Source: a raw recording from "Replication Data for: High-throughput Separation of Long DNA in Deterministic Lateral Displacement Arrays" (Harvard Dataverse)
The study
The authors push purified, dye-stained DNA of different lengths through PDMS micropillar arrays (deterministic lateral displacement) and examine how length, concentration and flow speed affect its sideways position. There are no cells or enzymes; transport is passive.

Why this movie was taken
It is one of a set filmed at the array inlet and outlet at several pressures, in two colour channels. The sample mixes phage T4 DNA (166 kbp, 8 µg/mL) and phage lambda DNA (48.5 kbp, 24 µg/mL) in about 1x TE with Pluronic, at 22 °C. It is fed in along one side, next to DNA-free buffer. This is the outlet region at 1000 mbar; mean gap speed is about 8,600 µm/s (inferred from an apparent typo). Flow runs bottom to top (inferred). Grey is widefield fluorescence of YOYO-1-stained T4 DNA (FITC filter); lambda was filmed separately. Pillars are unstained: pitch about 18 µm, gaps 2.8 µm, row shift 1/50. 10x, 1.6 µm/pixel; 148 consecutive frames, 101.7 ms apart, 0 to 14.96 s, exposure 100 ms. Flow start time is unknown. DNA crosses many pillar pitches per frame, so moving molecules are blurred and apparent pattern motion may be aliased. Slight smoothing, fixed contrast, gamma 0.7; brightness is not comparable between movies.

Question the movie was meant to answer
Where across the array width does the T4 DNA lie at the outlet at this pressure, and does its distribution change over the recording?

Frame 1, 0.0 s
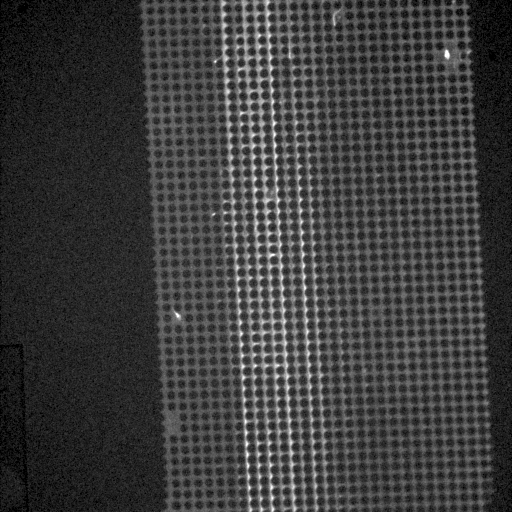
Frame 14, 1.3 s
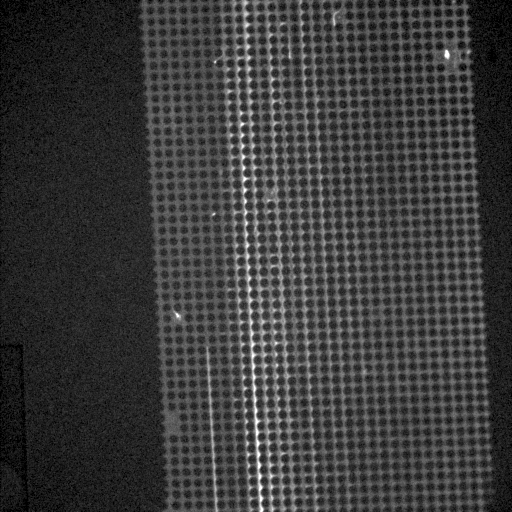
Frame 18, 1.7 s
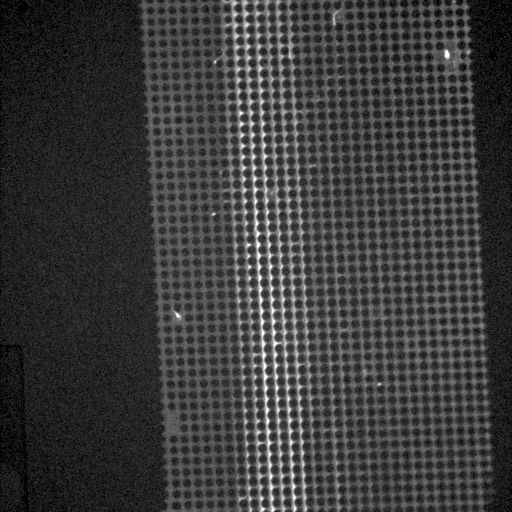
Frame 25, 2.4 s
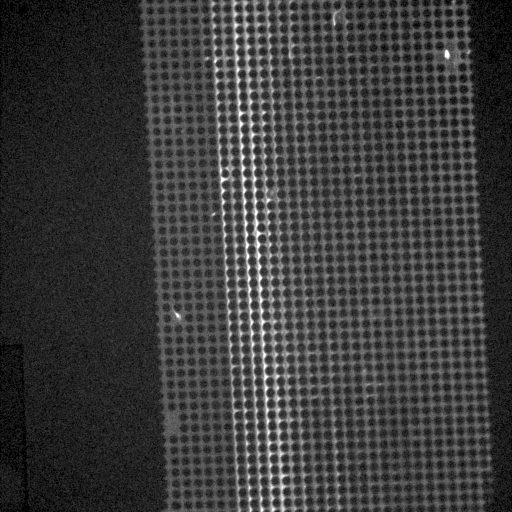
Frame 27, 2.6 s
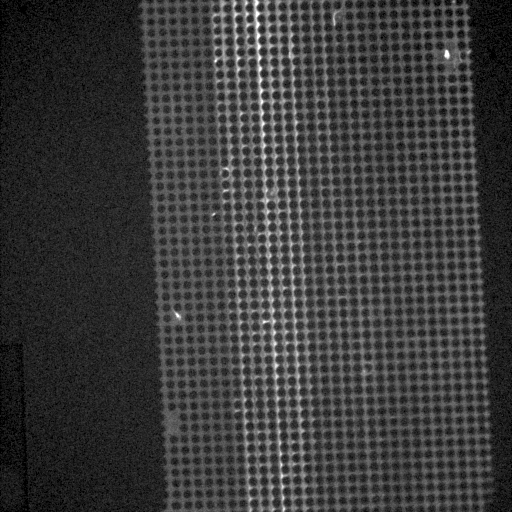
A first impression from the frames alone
T4 load jumps between lanes in fractions of a second inside an almost fixed envelope. Frames show the dominant lane, the number of loaded lanes and the total signal changing within 0.1-0.5 s (two lanes at 3.1 s, about seven at 3.4 s, left-edge lane dominant at 15.0 s), while the left edge moves only about a lane. Loaded lanes are often separated by a weak one (3.7, 6.1, 11.1, 14.5 s). Patterns hold their lanes across the field. Known: one-fiftieth bumping gives at most about one lane over this field and T4 diffuses far less than a pitch, so the reshuffling was set upstream. Inference: patchy or clumped supply, or elastic disturbance upstream. The background does not predict such strong unsteadiness at 32 µg/mL total DNA.

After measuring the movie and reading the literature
DNA patches flicker between lanes, drifting with flow
In a pillar-array DNA sorter the long DNA reaches the outlet unevenly, in patches a fraction of a millimetre long in partly independent lanes, and because the flow carries these patches past the camera in about a tenth of a second the lanes seem to flicker at random.

The origin of this unevenness cannot be tested here: there is no inlet film, bead tracer, dye-only run or dilution series, and only one T4 movie per pressure.

What is seen is clear. T4 DNA leaves the sorter in a band about nine lanes wide whose envelope scarcely moves while lane loads fluctuate. Field-averaged signals vary by 29-50% in 8 of 9 lanes, the brightest lane changes in 46% of frame steps, and the total varies 16%, against 1.7% in blank background. Patterns entering at the bottom reach the top of the same lane about one frame later (r = 0.79), so they were made upstream. The apparent alternation of loaded and weak lanes is not above chance in any of four T4 movies.

The slower movies show what the flicker is. At 100 and 200 mbar, lane-bound stripes of bright and dim DNA move up with the flow at about 0.6 and 1.1 mm/s. In 3 of 4 T4 movies (100, 200, 1000 mbar) memory is lost over roughly the same distance, to 0.25-0.34 at half a millimetre and near zero at one. Smearing a structureless pattern by the exposure does not give this memory. The agreement is approximate: small-block tests predict more memory at 1000 mbar than observed (0.41-0.51 against 0.34), so patches there are shorter, within about twofold; an earlier closer match was helped by averaging over the common field. The 3000 mbar movie contradicts a single frozen pattern: contrast and memory are both too high. Added elastic disturbance or the different pressure source above 1 bar could explain this.

The mechanism is inferred. Neighbouring lanes share little at 200-3000 mbar but more than nothing: correlations are 0.18, 0.12 and 0.10, the last two above chance, and 0.47 at 100 mbar. Uneven supply may therefore contribute, alongside T4 clusters or DNA snagging on and leaving pillars. Elastic instability stays a serious rival, since even slow flow stretches T4 strongly.

The source paper, PMC9611613, is the nearest known work. It already reports instabilities in this mixture, citing a 3 bar video, and half-millimetre concentration variation in denser T4, attributed to entanglement and viscoelasticity; it also proposes 'super-molecules'. The unsteadiness is thus not unexpected, contrary to the first reader. What I did not find in its text, or in passages of two later DNA-wave papers, is the lane-resolved measurement and similar patch length across slow and moderate speeds. Supplements were not readable. This is a modest new case of a known kind.

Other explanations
1. Elastic (viscoelastic) instability upstream: about 35%. For: the authors invoke it; Deborah numbers for T4 are about 950 or more over the plotted range. At 3000 mbar block lag-1 ACF is 0.24 (0.15-0.28), although a 300 µm pattern carried past should give 0.07, and field CV is 0.49 against 0.26 expected from averaging the 1000 mbar movie. Something longer or stronger acts there. Confound: pressures above 1 bar used a different manifold. Against it as a speed-triggered cause at 1000 mbar: relative unevenness is no smaller at 100 and 200 mbar. An instability already saturated at 0.6 mm/s is not excluded.
2. Uneven supply at the inlet: about 20%. For: at 100 mbar neighbours share signal (r 0.47, chance up to 0.22; variance ratio 2.56, chance up to 2.05); neighbours are also weakly positive at 1000 and 3000 mbar (0.12, 0.10, both above chance) and borderline at 200 (0.18). Against: most lane variance is not shared at 200-3000 mbar.
3. Whole-stream lateral swaying: under 5% as the main cause at 1000 mbar (five-lane r -0.08, within chance). At 3000 mbar a slight anticorrelation exceeds chance (-0.107, limit -0.088), so some swaying may occur there.
4. Lamp, camera or pressure noise: under 3%.
5. Counting noise of single molecules: under 5%. My rough estimate from published flow and concentration is several hundred T4 per lane per frame, a few percent noise; channel depth was not available.
6. Aliasing and exposure smear: explain why transit looks like jumping, but not its amplitude or memory.

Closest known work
Nearest: PMC9611613 (opened; source). Same: unsteady T4 stream, instabilities acknowledged in this mixture, 0.5 mm concentration variation in denser T4. Differs: instability described above about mm/s at C/C* about 8.8; here lane-wise unevenness is already seen at about 0.6 mm/s at T4 C/C* about 0.53. Left as new: lane-resolved measurement and the distance-not-time memory in 3 of 4 T4 movies.
PMC10893274 (opened, passages). Same group, lambda at 400 µg/mL (C/C* about 4): array-wide waves and vortex shedding that grow with flow rate. Differs: concentrated and laterally coupled.
PMC10603618 (opened, passages). Lambda above overlap, triangular pillars, waves with a Deborah-number onset. Differs: collective waves with a threshold.
PMC5430809 (search abstract only, not opened). Elastic turbulence in entangled DNA in a rheometer.

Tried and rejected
Special alternation of loaded and weak lanes: not above chance in 0 of 4 T4 movies.
Lateral swaying as main cause at 1000 mbar: no significant negative coupling.
Lamp or camera fluctuation.
Exactly constant patch length: small-block test gives 1000 mbar shorter than the slow movies.
Same frozen pattern at 3000 mbar: fails.
White or very short patterns smeared by exposure: memory too low.
Full lane independence: neighbours exceed chance at 100, 1000 and 3000 mbar, borderline at 200.
Inlet or 1000 mbar lambda movie: unavailable.
Delay-by-distance speeds at 100 and 200 mbar unreliable with a short lag window; the lag-shift maximum was used.
Principal components: no dominant mode (first 20%).
Lambda as a control: differs in dye, filter, length and molecule number.

